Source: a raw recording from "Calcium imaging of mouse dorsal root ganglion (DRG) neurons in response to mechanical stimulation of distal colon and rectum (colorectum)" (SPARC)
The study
The authors keep DRGs connected to the colorectum ex vivo, in Krebs solution at 32–34°C, and record sensory neurons while the colorectum is distended, sheared by fluid flow along its lining or exposed to chemicals. They ask which neurons respond and in which ganglia they lie.

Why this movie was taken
It is one of many routine recordings across ganglia, mice and stimuli, not chosen for its content. It shows the L5 DRG of a female mouse, 19.7 weeks, zymosan group (treatment not detailed in the record). VGLUT2 sensory neurons express GCaMP6f, brighter when calcium rises. The stimulus, read from the file name, is probably graded distension (15 to 60 mmHg); onset times are not recorded. "Lyr2" may mean a second focal layer, which is unconfirmed. Top: widefield fluorescence, reduced in size. Bottom: the same field aligned, showing each spot's rise over baseline relative to its surroundings (black none, white 4%), lightly smoothed. It hides field-wide changes, and movement, focus shifts or debris can light it up. 175 frames, one in 12 of 2100, cover about 35 s (timing inferred), so brief events can be missed. Scale unknown. Only a small share of a ganglion's neurons serve the colon.

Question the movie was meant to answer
Do any neurons in this ganglion change their calcium signal during the recording, and if so which, when and for how long?

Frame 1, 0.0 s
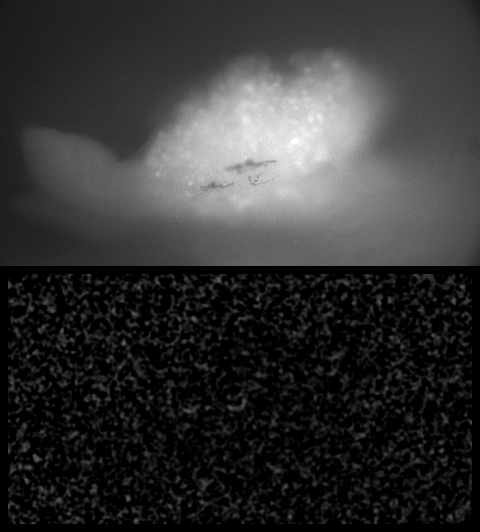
The L5 dorsal root ganglion packs sensory neuron cell bodies into the swelling where the dorsal root joins the spinal nerve. Each neuron sends one axon branch to the periphery and another toward the spinal cord. Distending the colon stretches mechanosensitive afferent endings in its wall. If they fire, spikes travel toward the cord and can also invade the cell body, where voltage-gated channels admit calcium and GCaMP6f brightens. In intact mouse DRG, GCaMP6f separates single spikes up to about 4 Hz, while faster firing merges into a raised signal (PMC6513768), so a spike train should appear as a lit soma, longer if firing is sustained. In that preparation only 0.9% of 791 lumbosacral colorectal afferents lay in L5, against 90.8% in L6, so few responders, or none, are expected here.

At this moment the ganglion looks quiet. Many round VGLUT2 somata stand out against haze from deeper cells, and a few are much brighter, which may reflect more indicator or higher resting calcium rather than firing. The paler lobe at one end is probably nerve or root, and the dark branching streaks are probably pigment cells or surface material. The change map holds mostly noise-level speckle, inside and outside the ganglion alike. The faint arcs over the middle of the ganglion outline no soma and lie away from the streaks, so they are more likely optical than neuronal.

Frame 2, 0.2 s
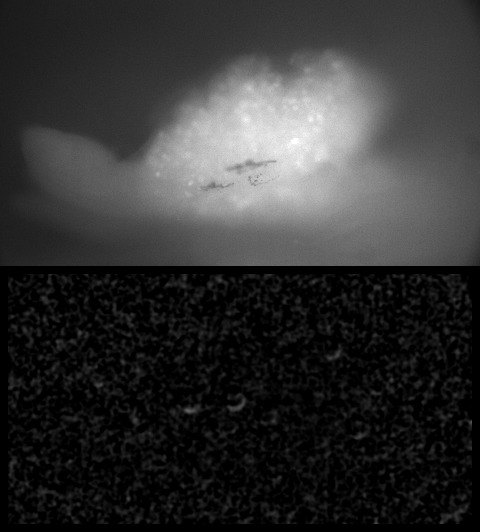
The ganglion still looks quiet. No VGLUT2 neuron shows a convincing calcium rise over this fifth of a second, and the bright somata keep their places and relative brightness, so their brightness still reads as resting signal rather than firing.

The thin crescents over the ganglion stand out more clearly only because the speckle around them has dropped; they were already present, at nearly the same strength, in the first frame. A firing neuron should fill with signal across its whole round soma, because calcium entering through voltage-gated channels spreads through the cytoplasm. These marks instead light one curved edge, all as cups facing the same way, which fits something other than several neurons firing at once. The tissue has not shifted between these two frames, so marks fixed in the optics are a likelier source than a fresh movement. A weak response hidden beneath them cannot be excluded.

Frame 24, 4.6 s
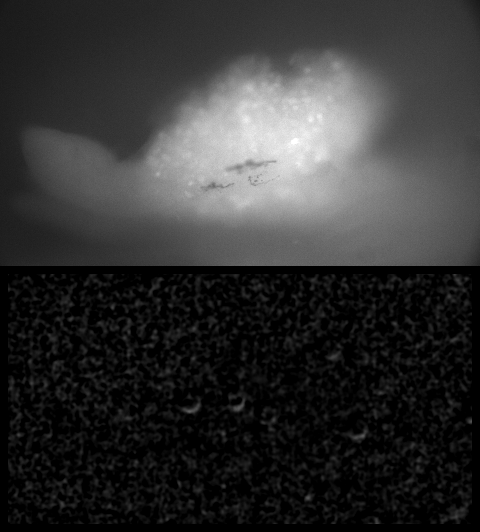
The ganglion stays quiet for another four seconds: no VGLUT2 soma fills with signal, and the bright neurons hold their relative brightness, as expected for steady resting calcium. Either the colon has not yet been distended, or it has and these neurons do not respond strongly enough to detect; so far nothing separates the two.

The cup-shaped crescents persist at the same few sites with almost constant strength, and the one in the lower part of the ganglion is slightly clearer. A brief burst would have faded within about a second, and sustained firing should light a whole soma. Tissue movement alone is an incomplete explanation, because the brightest somata should then show edges too; marks fixed in the optics, displaced by alignment, are a better one. Their steadiness implies that the preparation is lying still.

Around 3.2–3.8 s a faint patch appears at the ganglion's margin near the pale lobe, beside a darkened strip, then disappears. That pairing suggests a small local movement rather than calcium entry.

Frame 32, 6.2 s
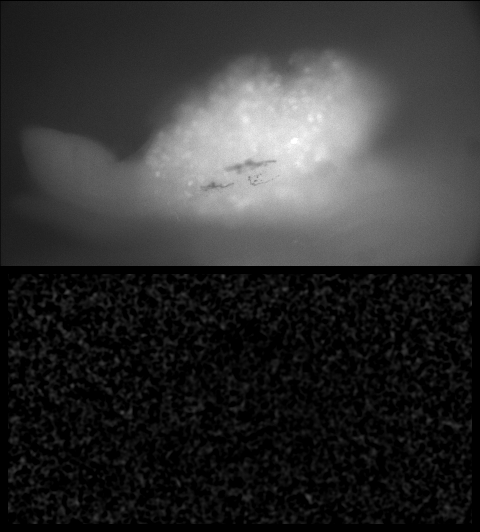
The preparation leaves its starting position: a shift begins at about 5.1 s and is still held at 6.2 s, a small fraction of a soma's width. One reason could be the first distension step, with the filling colon pulling on the ganglion through its nerves, although one shift alone cannot show that. The neurons themselves stay quiet: no VGLUT2 soma gains or loses calcium signal detectably, and the bright neurons keep their relative brightness.

The crescents reveal the shift. They weaken within about a second and have almost gone by 6.2 s, while the two central ones flatten from cups into streaks. Cytoplasmic calcium clearing from a neuron should dim a whole soma without reshaping its edge. The change fits tissue sliding relative to marks fixed in the optics, with alignment following the tissue.

At 5.4–5.6 s a faint branching mark crosses the notch where the pale lobe meets the ganglion, then vanishes. It lies near the earlier marginal patch and follows no soma outline, so this junction probably moves slightly.

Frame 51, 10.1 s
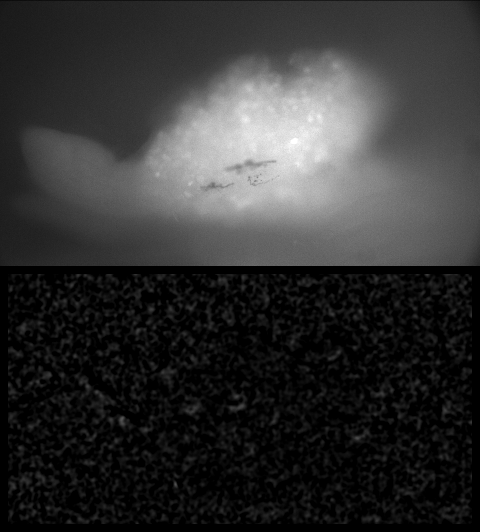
The preparation holds its small shift until about 9.7 s and then snaps back within about 0.4 s, close to where it started. A hold of four to five seconds with a quick return is what a pressure step would do if the distended colon tugs on the ganglion; a closely matching preparation uses 5 s steps (PMC6513768). Bath flow or drift would be less likely to hold and release so cleanly. If this was a step, it drove no detectable response: no VGLUT2 soma fills with signal, and the brightest neurons keep their places and relative brightness.

During the hold the change map stays near noise level. By 10.1 s the crescents reappear over the middle of the ganglion and toward its far side, as cups, the orientation they had at rest. At the same time a thin bright line, paired with a dark strip, runs near the pale lobe's border into the notch. Firing neurons would not outline tissue that shows no somata, so the tissue edge probably moves as the ganglion springs back.

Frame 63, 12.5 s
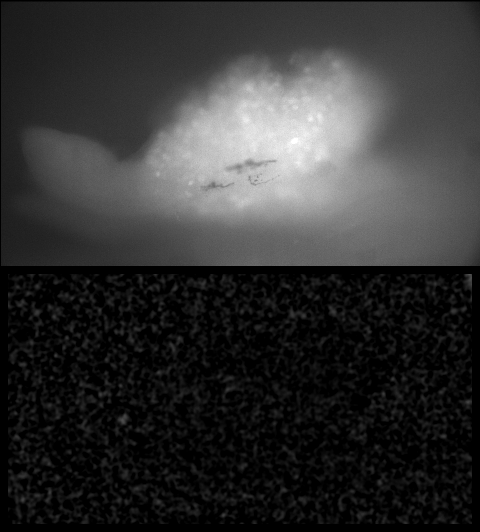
The preparation rests until about 11.5 s and then shifts again in the same direction as before, passing the earlier displacement by 12.1 s and moving on. A second, larger pull soon after the first would suit a rising series of distension steps. The ganglion stays quiet through its onset: no VGLUT2 soma shows a sustained, cell-filling calcium rise, and the bright neurons keep their relative brightness.

The crescents strengthen by 10.5 s, last until about 11.7 s, then fade together within roughly 0.4 s. Neurons would rarely stop firing in such unison, and their calcium would dim whole somata. A faint cap then begins to form on the opposite edge of a central site, as expected if tissue slides past a fixed optical mark. The line by the pale lobe had already gone by 10.5 s, so the lobe's edge does not simply follow the ganglion.

At 12.5 s a small spot lights at the notch where the pale lobe meets the ganglion, matching the brightest point of that line. No soma is resolved there, so recurrent edge movement or drifting debris is likelier than a neuron's response.

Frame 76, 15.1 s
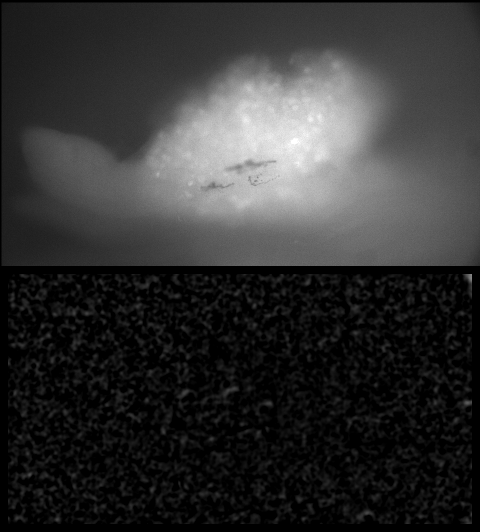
The preparation stays displaced, further than in the first shift and still creeping outward, as if the distended colon were keeping up its pull. If this is a second pressure step, the neurons do not answer it: no VGLUT2 soma fills with signal, and the brightest neurons keep their relative brightness.

The central crescents have reversed. From about 13 s faint caps stand on the opposite edges of the sites that held cups at rest, and they strengthen to 15.1 s, while the cell-free bath corner brightens with them. Calcium would brighten or dim a soma in place, without switching its lit edge, and a corner without neurons cannot report it. Both changes fit tissue moving past fixed features of the optics.

The spot at the notch by the pale lobe disappears by 12.9 s, is clear at 14.1–14.7 s and is almost gone by 15.1 s. A neuron firing in short bursts could flicker this way, but no soma is resolved there, and at 14.7 s a faint line along the lobe's border runs into the spot. Repeated movement of that edge is likelier, and the return to the same place argues against drifting debris.

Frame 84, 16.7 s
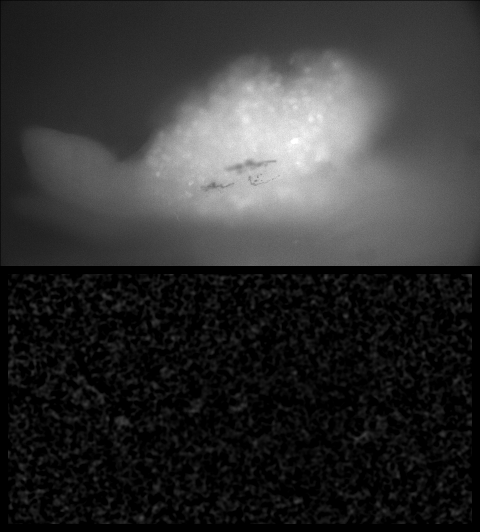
The preparation holds its second displacement until about 16.1 s and then springs back, close to its resting position by 16.7–16.9 s. The hold lasted between four and five seconds, like the first but with a larger excursion, which strengthens the reading that a stepped stimulus is pulling the tissue. The ganglion stays quiet during both the hold and the release: no VGLUT2 soma fills with signal, and the brightest neurons keep their places and relative brightness.

The central caps last until about 16.1 s and have gone by 16.5 s. At 16.7 s faint patches lie on the opposite edges of two of their sites, where the resting cups are starting to form again. Calcium clearing from a neuron would dim the soma in place, so this switch of edge suits tissue sliding past fixed marks.

As the caps go, the notch spot returns along with a faint line near the pale lobe's border, which had also appeared briefly at 15.7 s without a clear spot. A neuron firing at the notch should not light a neighbouring tissue edge, so this pairing supports small movement of the margin, partly separate from the main shift.

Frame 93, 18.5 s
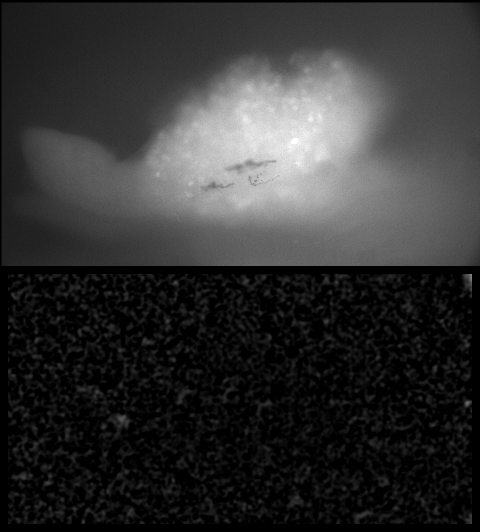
The preparation rests at its starting position from 16.9 to 17.9 s and then shifts a third time, crossing over at about 18.1 s. The onset comes about 6.4 s after the previous one, so the pulls now look regular, as a timed series of distension steps would make them. The ganglion stays quiet: no VGLUT2 soma fills with signal, and the brightest neurons hold their relative brightness.

During the rest the crescents are cups again, including one toward the far side; they fade at 18.1 s, and by 18.5 s faint caps stand on the opposite edges. At the same moment the empty bath at the far corner brightens and the aligned image shows wider blank margins, so alignment is correcting a real displacement. A corner without neurons cannot report calcium, so the crescents are best read as marks fixed in the optics, uncovered as the tissue moves.

The notch spot by the pale lobe, weak or absent during the rest, returns at 18.5 s. It has also lit while the tissue was still, so it is not a simple marker of this movement.

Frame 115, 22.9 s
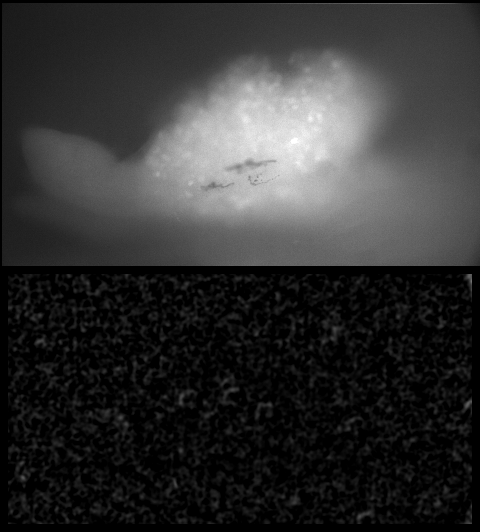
The preparation holds a third displacement, the largest so far, for the whole of these four seconds. If each pull marks a distension step, pressure is now well above the first step, and the L5 neurons still do not answer: no VGLUT2 soma fills with signal, and the brightest neurons keep their places and relative brightness. A brief burst could still fall between the sampled frames, but firing sustained through the step should show.

The central caps that began at 18.5 s strengthen by 19.3 s, are clearest around 20.7–22.1 s and remain, slightly weaker, at 22.9 s. Similar short arcs appear beyond the ganglion near the field's lower edge, where no somata are visible. Calcium in neurons is unlikely to explain those, so they strengthen the case for fixed optical marks exposed as alignment follows the tissue.

The notch spot by the pale lobe weakens by 19.3 s and is not distinct at 20.7 s, then a faint, diffuse patch shares the map with clear caps at 21.5–22.1 s. The margin therefore probably moves partly independently of the main pull.

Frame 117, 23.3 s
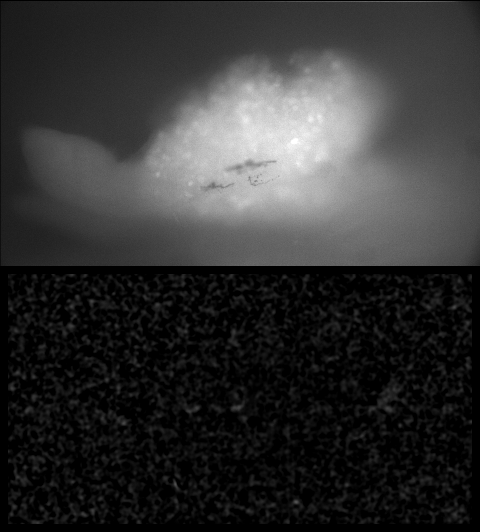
The preparation springs back from its third held displacement to near its resting position within about 0.4 s. Such a quick release after nearly five seconds fits pressure being dropped between distension steps. The ganglion stays quiet: no VGLUT2 soma fills with signal or fades from a raised level, and the brightest neurons keep their relative brightness, so no response was held through the step.

The central caps vanish by 23.1 s, then two cups return at 23.3 s, the resting orientation, while the blank margins left by alignment shrink. Calcium entering or leaving a neuron would brighten or dim its cytoplasm in place, without switching the lit edge. This reversal, repeated at each pull and release, is good evidence that displacement of the tissue relative to fixed optical marks produces the crescents.

The notch spot by the pale lobe is visible at 23.1 s and weakens by 23.3 s. A faint, diffuse patch also develops at the ganglion's far margin, where no somata are resolved; the blurred tissue edge shifting is likelier than neurons firing.

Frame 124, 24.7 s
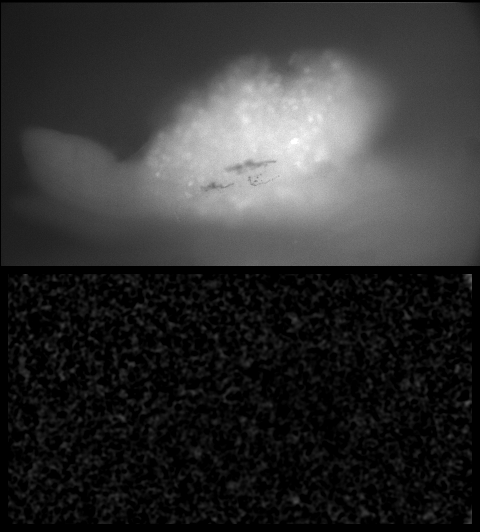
The preparation rests for just over a second and then begins a fourth shift at 24.4–24.7 s, again about 6.5 s after the previous onset. That regularity makes a timed distension series more likely than bath flow or drift. The ganglion stays quiet during the pause and at this new onset: no VGLUT2 soma fills with signal, and the brightest neurons keep their relative brightness.

The diffuse patch at the far margin holds to 23.5 s, weakens by 23.7 s and is gone by about 24.1 s. That decay would suit a brief calcium transient, but the patch has no soma outline and it appeared with the release, so a shift of the blurred tissue edge remains likelier.

The central cups persist to about 24.3 s, weaken at 24.5 s and have gone by 24.7 s, leaving a faint arc where a cap would form. The cell-free bath corner starts to brighten with them, as it did at the earlier shifts, so the tissue is moving in the same direction as before.

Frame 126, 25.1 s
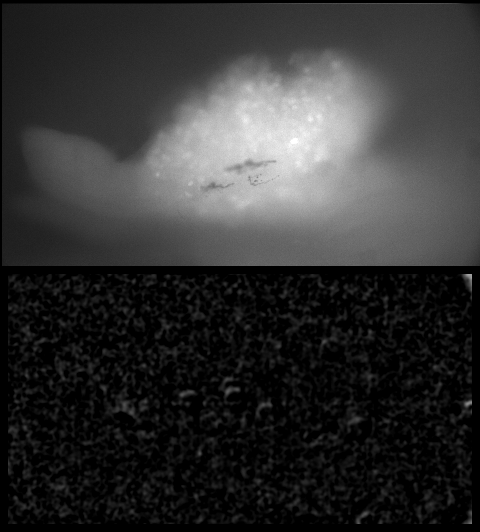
The preparation completes its fourth shift within half a second, to a displacement at least as large as the third. If the pulls mark a rising pressure series, this is the step most likely to recruit high-threshold afferents, the only class found in L5 in a matching preparation (PMC6513768). No VGLUT2 soma fills with signal at its onset, and the brightest neurons keep their relative brightness.

The central crescents return together by 24.9 s as caps, the opposite way round from the resting cups, and sharpen slightly by 25.1 s. A distension step could recruit several afferents this synchronously, but the cell-free bath corner brightens with them and an arc appears near the lower edge, beyond any resolved somata. A shared displacement therefore fits better.

By 25.1 s a diffuse patch also lights beside the notch near the pale lobe, with a darkened strip directly alongside. Calcium entry would not need that dark partner, whereas a shifting tissue edge would produce both. It appears after the crescents, so the margin probably moves partly independently.

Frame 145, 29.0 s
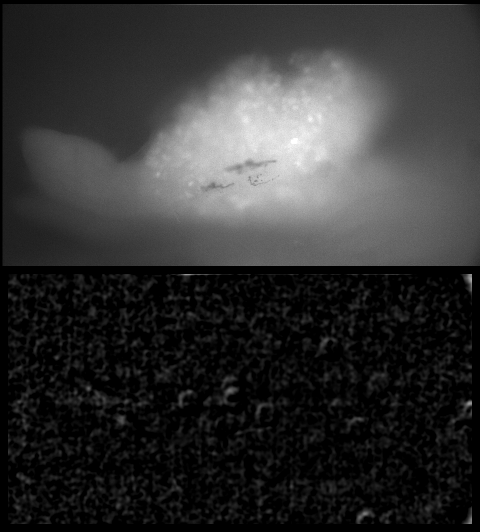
The preparation holds its fourth and largest displacement, roughly half a soma's width from rest, throughout these four seconds. This is probably the strongest distension of the series, and the L5 neurons still stay quiet: no VGLUT2 soma fills with signal, and the brightest neurons keep their relative brightness. A brief burst could fall between sampled frames, but firing that outlasted a second or two should show.

The crescents are present in every frame checked from 25.1 to 29.0 s, long enough to resemble afferents firing through a held distension. However, they deepen from caps into C-shapes lit along one side, and the arc beyond the resolved somata takes on a similar orientation. Calcium entry would not turn the lit edges together, so a slight change in the direction of pull fits better.

At the notch by the pale lobe, the patch and its dark partner thin by 25.7 s and are gone by 26.4 s. Weak marks then come and go at shifting positions, until a spot and a faint band along the lobe's border appear at 29.0 s. This wandering favours a moving tissue margin over one neuron firing repeatedly.

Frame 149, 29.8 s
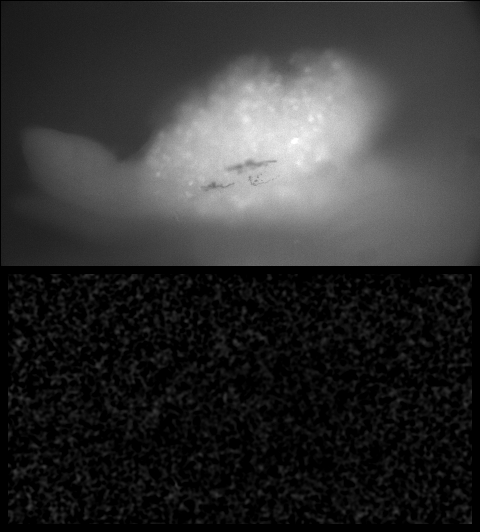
The preparation is released from its fourth displacement and is passing back toward its resting position. The hold lasted about five seconds, the longest and largest of the four, as expected if the last distension step has ended. The ganglion stays quiet: no VGLUT2 soma fills with signal, and the brightest neurons keep their relative brightness.

The caps, present for nearly five seconds, hold to 29.4 s, weaken by 29.6 s and are gone by 29.8 s, together with the bright cell-free bath corner and the arc beyond the resolved somata. Neurons that had fired that long would be loaded with calcium, which pumps and mitochondria take time to clear, so their somata should glow as they dimmed. Instead the map drops to bare speckle within about 0.4 s and leaves no soma-shaped remnant, which is further evidence against a held response.

The spot and faint band near the pale lobe weaken by 29.2 s and disappear by 29.4 s, before the caps fade, so the margin again seems to move partly independently.

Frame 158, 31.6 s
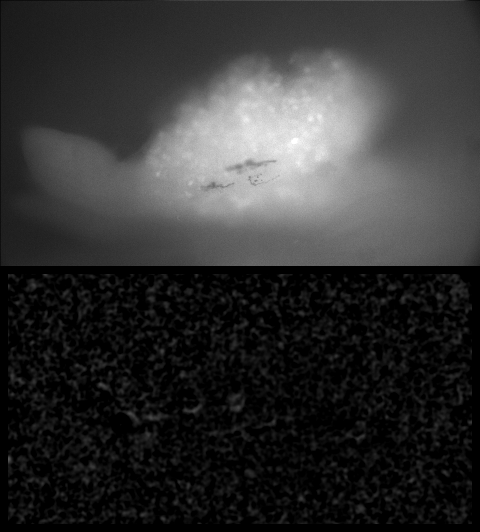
The preparation completes its return by about 30.2 s and then lies still, a little short of its original position, as tissue might after repeated stretch. No new pull follows in the time by which the earlier spacing would have brought one, so the series may be over. The ganglion stays quiet: no VGLUT2 soma fills with signal, and the brightest neurons keep their places and relative brightness, so no after-discharge appears either.

By 30.2 s the crescents are back at the central sites as cups, the resting orientation, and they strengthen slightly by 31.0–31.6 s. The central one farther from the pale lobe thickens enough to suggest a partly filled soma, but it brightens at a site where edges have repeatedly flipped, so an optical mark remains likelier than calcium entry.

By 31.4 s the notch beside the pale lobe shows a darkened disc with one lit rim and a faint band leading into the ganglion. A firing neuron would not need that dark partner; the tissue margin shifting there would give both. It starts while the ganglion itself is still, so the margin is moving on its own.

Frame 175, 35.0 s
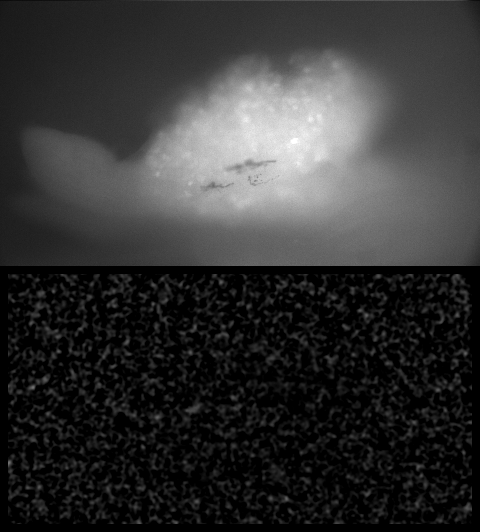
The ganglion ends the recording quiet and at rest: no VGLUT2 soma fills with signal in these last 3.4 s, the brightest neurons keep their relative brightness, and the preparation does not shift again.

The cups persist at near-constant strength to the end; in the final frame stronger speckle hides all but a short streak. The thicker mark that resembled a partly filled soma splits into two thin streaks by 32.8 s, which argues further against calcium filling a cell body. At the notch, the disc and band are gone by 32.2 s, and a patch with a faint line returns at 33.4 s and fades by 33.8 s, as a shifting margin would.

Over the whole recording, no neuron shows a convincing calcium response, even though the tissue was pulled four times, each time further and for about five seconds, as graded distension would do. No resolved soma rises by more than about 1% in time with those pulls, and the rises that come closest lie on optical marks or near noise. That fits the very few colonic afferents in L5, about 0.9% of the lumbosacral total in a matching preparation (PMC6513768). Small or brief responses, or responses in deep cells, remain possible.

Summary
The L5 ganglion holds cell bodies of sensory neurons. If distension makes colonic afferents fire, spikes can also invade the soma, where calcium entry through voltage-gated channels should brighten GCaMP6f throughout the cell body. Over 35 s, no VGLUT2 soma did this convincingly, and the brightest neurons kept their relative brightness.

The main event was mechanical. The preparation was displaced four times, at about 5.2–9.9, 11.7–16.5, 18.0–22.9 and 24.5–29.6 s, each time further than or at least as far as before, reaching about half a soma's width, and returned to near its starting position between pulls. Crescents at fixed sites report this: cups at rest, almost absent in the first pull, reversed to caps in the other three. They occupy the same places in another distension recording of this ganglion, at a different focus, so they are marks in the optics, not cells. That recording shows the same staircase about 0.6 s earlier; a shear recording does not. Four holds of about 5 s match the 15, 30, 45 and 60 mmHg steps used in a closely matching preparation (PMC6513768), so the distended colon probably tugged the ganglion through its nerves. Marks at the notch beside the pale lobe came and went independently of the steps, and recur in the shear recording, so that margin probably moves on its own.

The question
I can name no responding neuron, onset or duration. Because the displacement probably times the distension, the movie says more than its missing stimulus record suggests: the resolved L5 somata did not give large, sustained responses at any step. No soma site rose by more than about 1% in time with the pulls, and the whole ganglion did not brighten with them. An L6 recording from another animal, examined the same way, shows many somata filling by several per cent during the same staircase, so comparable responses here would have been seen. Only 0.9% of colorectal afferents recorded in that matching preparation lay in L5, all of them high-threshold (PMC6513768). Rises below roughly 1.5%, events of a few frames or less, deep cells and the very brightest soma, which is saturated, could be missed. Pressure at each step is inferred, not recorded.

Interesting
1. Neighbouring VGLUT2 somata differ markedly and stably in brightness. This could reflect subtype, indicator expression, depth or resting calcium. I am confident of the difference, not its cause. A calcium-insensitive reference fluorophore, ionomycin calibration and later subtype staining would help separate these.

2. Neither ongoing firing nor step-locked responses appear, although the animal belongs to the zymosan group. In other work, zymosan given into the colon makes mice hypersensitive to colorectal distension (PMC3477568). Such sensitisation may be absent here or confined to colonic afferents in other ganglia. Confidence is low: this is one short recording and treatment is unspecified. Full-rate recordings of retrogradely labelled colonic neurons, with saline controls and a depolarising test of viability, would address this.

3. The ganglion's movement may serve as a built-in record of the stimulus. The four-step pattern makes a link to distension very likely; the route, through the attached nerves, is a guess. Spontaneous colonic contraction is a weaker explanation, because it would not give timed, growing steps, and Krebs solution in the matching preparation already contained nifedipine, which relaxes gut muscle (PMC6513768). Recording luminal pressure alongside ganglion position, then slackening or cutting the nerve, would test this and could date distension in other recordings that lack onset times.

